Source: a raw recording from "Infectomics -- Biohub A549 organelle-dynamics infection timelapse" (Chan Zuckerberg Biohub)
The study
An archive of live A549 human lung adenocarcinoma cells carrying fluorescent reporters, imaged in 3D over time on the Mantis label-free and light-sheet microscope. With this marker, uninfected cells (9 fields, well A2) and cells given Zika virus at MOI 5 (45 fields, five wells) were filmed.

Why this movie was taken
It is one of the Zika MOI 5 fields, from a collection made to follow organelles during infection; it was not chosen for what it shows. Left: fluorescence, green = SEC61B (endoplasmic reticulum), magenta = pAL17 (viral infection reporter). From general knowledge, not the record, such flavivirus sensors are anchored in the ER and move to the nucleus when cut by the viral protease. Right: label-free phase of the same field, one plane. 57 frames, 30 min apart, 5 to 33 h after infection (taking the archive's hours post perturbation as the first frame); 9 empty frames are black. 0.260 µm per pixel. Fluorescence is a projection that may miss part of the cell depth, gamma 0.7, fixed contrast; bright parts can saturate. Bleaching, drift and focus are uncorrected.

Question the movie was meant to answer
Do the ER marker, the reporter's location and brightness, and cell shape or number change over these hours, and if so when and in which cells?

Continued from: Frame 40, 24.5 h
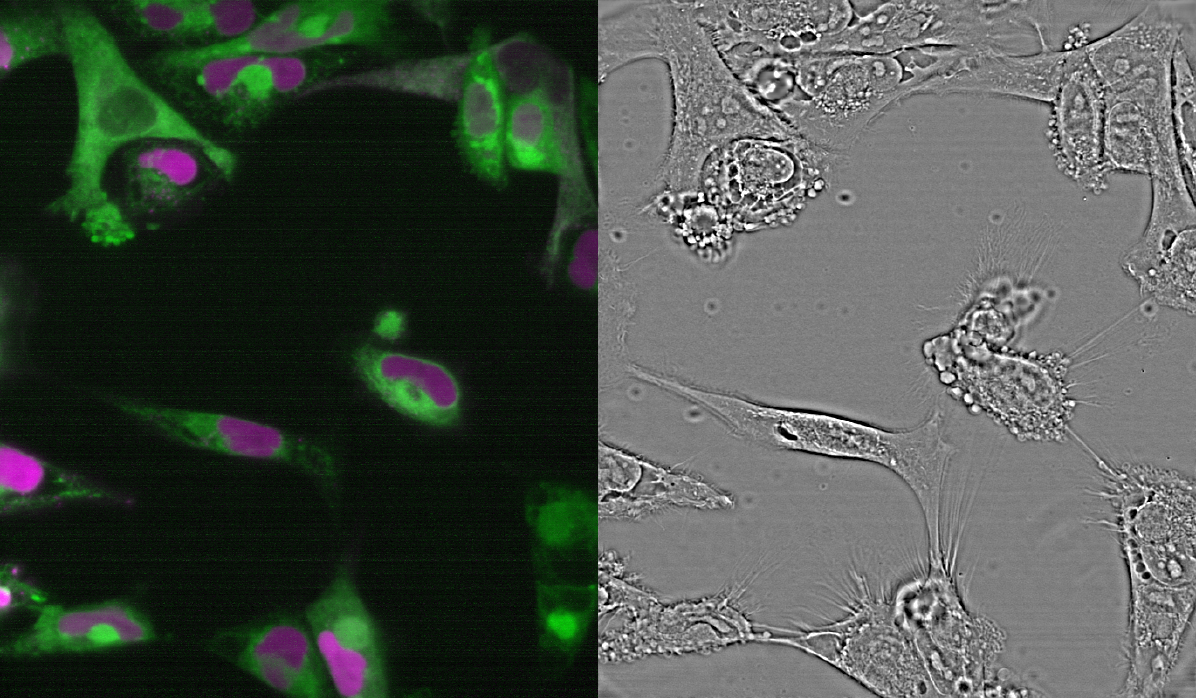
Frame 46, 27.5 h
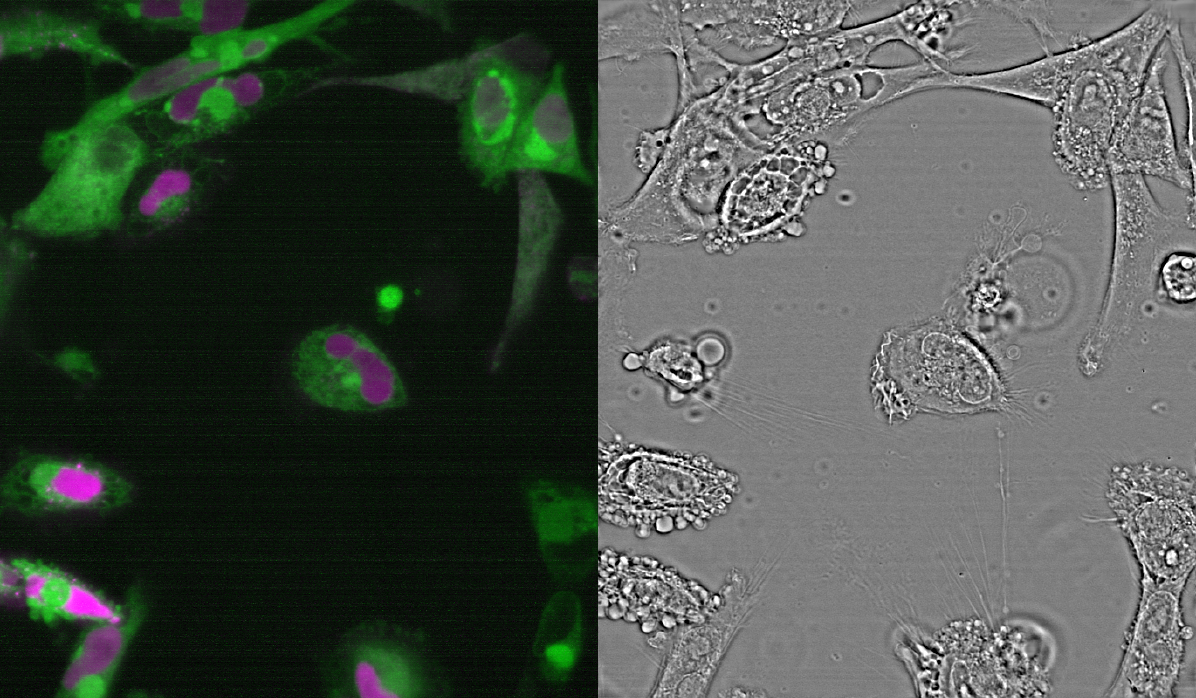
Cells keep dying, and those that die share little in ER layout. The centre-left spindle, the upper daughter of the 7 h chain division, loses its tether to the lower cells by 26.5 h and shortens, yet its nucleus stays intact at 27.0 h. By 27.5 h only a small blebbing body remains, with no pAL17-filled nucleus. It never built a compact ER ball, so that structure again fails to predict death. A reporter-positive cell at the right edge also rounds and blebs by 26.0 h. The chain cell's pAL17-containing blebs, in view at 25.0 h, merge into one swelling sphere by 26.0 h, and its reporter then fades, probably through secondary necrosis.

The SEC61B-bright upper-right cell now carries a ring of bright ER clumps around its nucleus, so even a pAL17-poor cell is remodelling.

The upper-left vacuolated cell fills with larger vacuoles as its nucleus shrinks. In other work Zika causes ER-derived vacuolation and paraptosis-like death (PMC6971992), which is plausible here.

Contraction is not always fatal: the cell beside the chain cell loses most of its blebs and respreads by 27.5 h around a two-lobed nucleus. The paired cell pulls down to the lower edge and blebs but keeps its bright nucleus, as do two strongly pAL17-positive lower-left cells.

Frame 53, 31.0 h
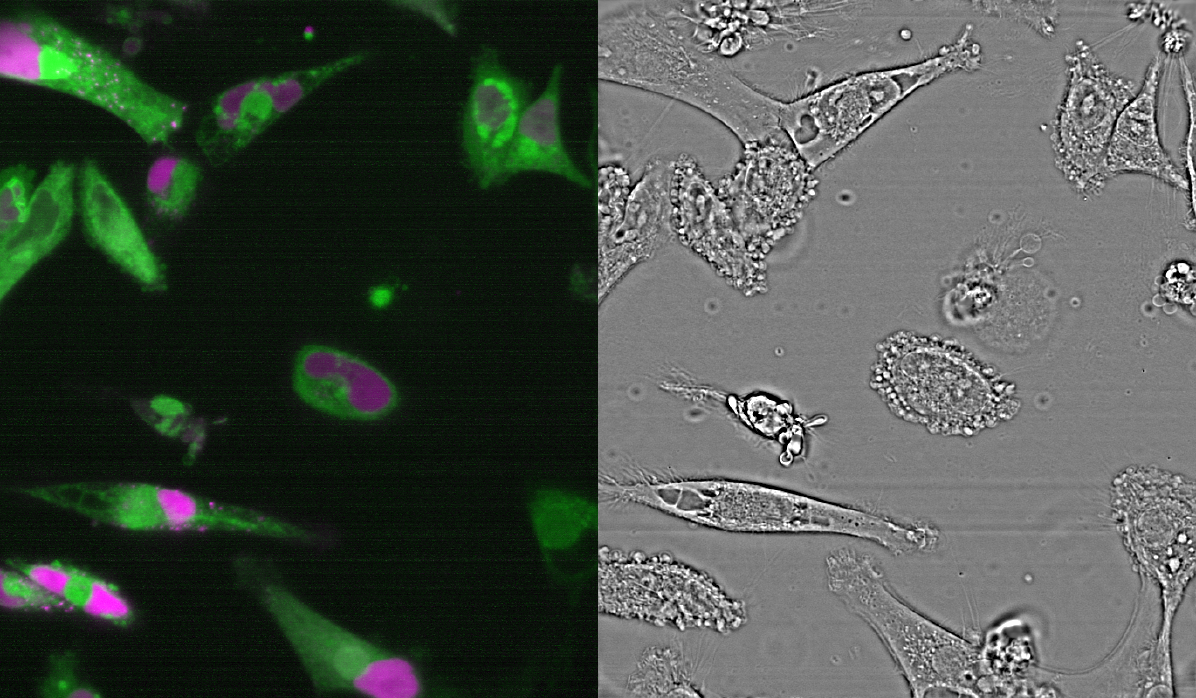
Division and recovery continue alongside death. The large SEC61B-bright upper-left cell with even ER is spread at 28.5 h, rounds into a smooth body with no distinct nucleus by 29.0 h, and has become two cells by 30.0 h. These respread as spindles and keep even ER, so this cell, uninfected or only weakly affected, could still complete mitosis.

The paired cell recovers as well. It stays rounded and blebbing at the lower edge through 29.5 h, then puts out a ruffled lamella at 30.0 h and by 31.0 h crawls up as a long cell, still with its strongly pAL17-positive nucleus and ER mass. A cell with every sign of infection can thus reverse prolonged blebbing.

The vacuolated upper-left cell corrects my paraptosis suggestion: its large vacuoles are gone by 30.0 h, while its pAL17-filled nucleus stays intact and SEC61B gathers beside it. Its vacuolation was reversible, probably osmotic or ER stress. One blebbing lower-left cell likewise smooths by 28.5 h and extends into a vacuole-bearing spindle, still strongly pAL17-positive.

The central cell's respreading did not last: it blebs around its whole edge from 28.0 h, though its nucleus persists. The dead centre-left cell stays shrunken. Nuclear pAL17 shows no clear new release.

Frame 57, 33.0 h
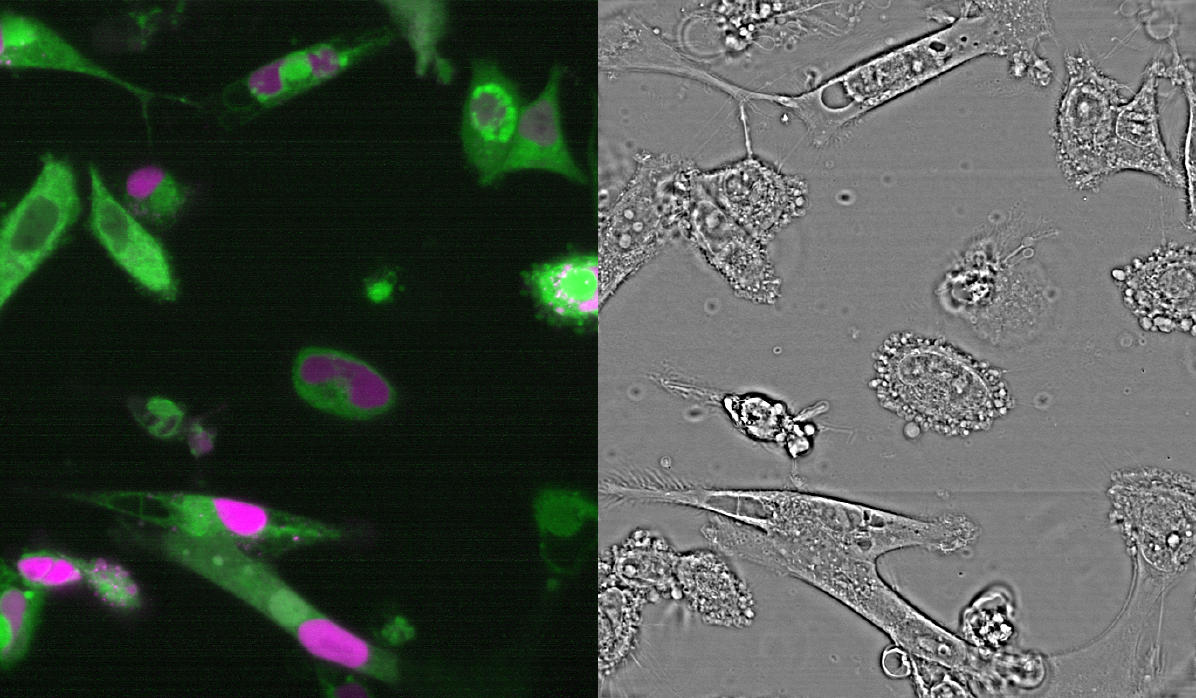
Late infection-like changes and recovery still run side by side as recording ends. The vacuole-bearing lower-left spindle gives the clearest late reporter rise: between 31.0 and 33.0 h its nucleus brightens by at least a quarter, reaching saturation in part, while its area grows by more than half. Shrinkage cannot concentrate the signal here, so continued pAL17 release and import is the best explanation, though the paired cell crawling against it complicates this reading. Its ER mass stays beside the nucleus, only slightly smaller.

The blebbing cell nearby still has an ER ball between its two nuclear lobes at 32.0 h; by 32.5 h the ball is gone and the lobes touch. Even a dense ER mass may therefore reorganise within half an hour, unless it rolled out of the imaged depth. Its weaker neighbour slides past and loses a distinct nucleus by 32.5 h, leaving granular remains, probably death.

A right-edge cell contracts into large blebs by 32.0 h around a pAL17-positive nucleus and bright ER ball, but is still intact at the end; the upper vacuolated cell blebs, then elongates again. Uninfected fields at these hours lack both ER masses and bright nuclear pAL17, so these mark infection here, but neither they nor blebbing predict a cell's fate.

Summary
SEC61B traces the ER, which Zika remodels into replication sites in other work; viral protease may release pAL17 into nuclei. At 5 h most cells had fine, even ER, and nuclear pAL17 and puncta resembled those of uninfected cells. Several cells divided between 6 and 12 h, so cycling continued. ER strands coarsened beside some nuclei by 10 h and became compact masses from 12 h, often with indented nuclei; a SEC61B-bright upper-right cell joined only from about 22.5 h. These masses usually outlasted nuclear shape changes and travelled with crawling cells, although one vanished at 32.5 h. The paired cell's nuclear pAL17 peaked at 13.5 h, largely as its nucleus shrank, then held a plateau. Deaths began clearly at 14.5 h and became more frequent from 19 h; some dead cells merged their blebs into swelling spheres, probably secondary necrosis. Others recovered: the paired cell respread at 30-31 h after hours of blebbing, and one cell with even ER divided at 29-30 h. Infection probably progressed unevenly.

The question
Yes for the population, only partly for single cells. In two overlapping uninfected fields of one well, compact ER masses were absent, typical nuclear pAL17 fell by about half after 8.5 h, and no clear death was seen in the frames viewed. In this field and two fields from other Zika wells, typical nuclear pAL17 was two to three times the uninfected level at 28.5 h, and dense ER covered about 4% of cell area against below 1%. Cells covered 43% of this field at 5 h and 33% at 33 h, while uninfected cover rose from 40-46% to about 80%; the two other Zika fields ended at 33-43%, one of them after starting sparse. Individual rises were clearest in a lower-left spindle (31-33 h). Some pAL17-poor cells formed ER masses without reporting. Baseline nuclear signal, nuclear shrinkage, bleaching, projection depth and migration prevent dating infection in each cell.

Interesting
1. ER masses persist through crawling and nuclear reshaping, yet one between nuclear lobes disappeared between 32.0 and 32.5 h. Uninfected cells with the same marker lack them, so SEC61B expression alone does not stack the ER. They match the perinuclear Zika replication compartments that form when ER clusters grow and merge (PMC10754076). Fairly sure they are viral, unsure how one was lost. Test with dsRNA and NS3 staining, full-depth imaging and electron microscopy.

2. Severe vacuolation and blebbing can reverse: the lower-right cell lost its vacuoles by 13 h, the upper-left cell by 30 h, and the paired cell respread at 30-31 h. Transient osmotic, ER or adhesion stress is possible, rather than commitment to death. Sure of recovery, not mechanism. Test with dextran uptake, ER-stress and caspase reporters.

3. A SEC61B-bright cell kept even ER and divided at 29-30 h despite MOI 5, while a similar cell died at 24.5 h. Some cells may escape or restrict infection, with death partly independent of ER masses; A549 cells can restrict Zika through type I interferon (PMC7290589). Low confidence. Test by tracking cells, then staining for viral RNA, interferon-response proteins and cleaved caspase-3.

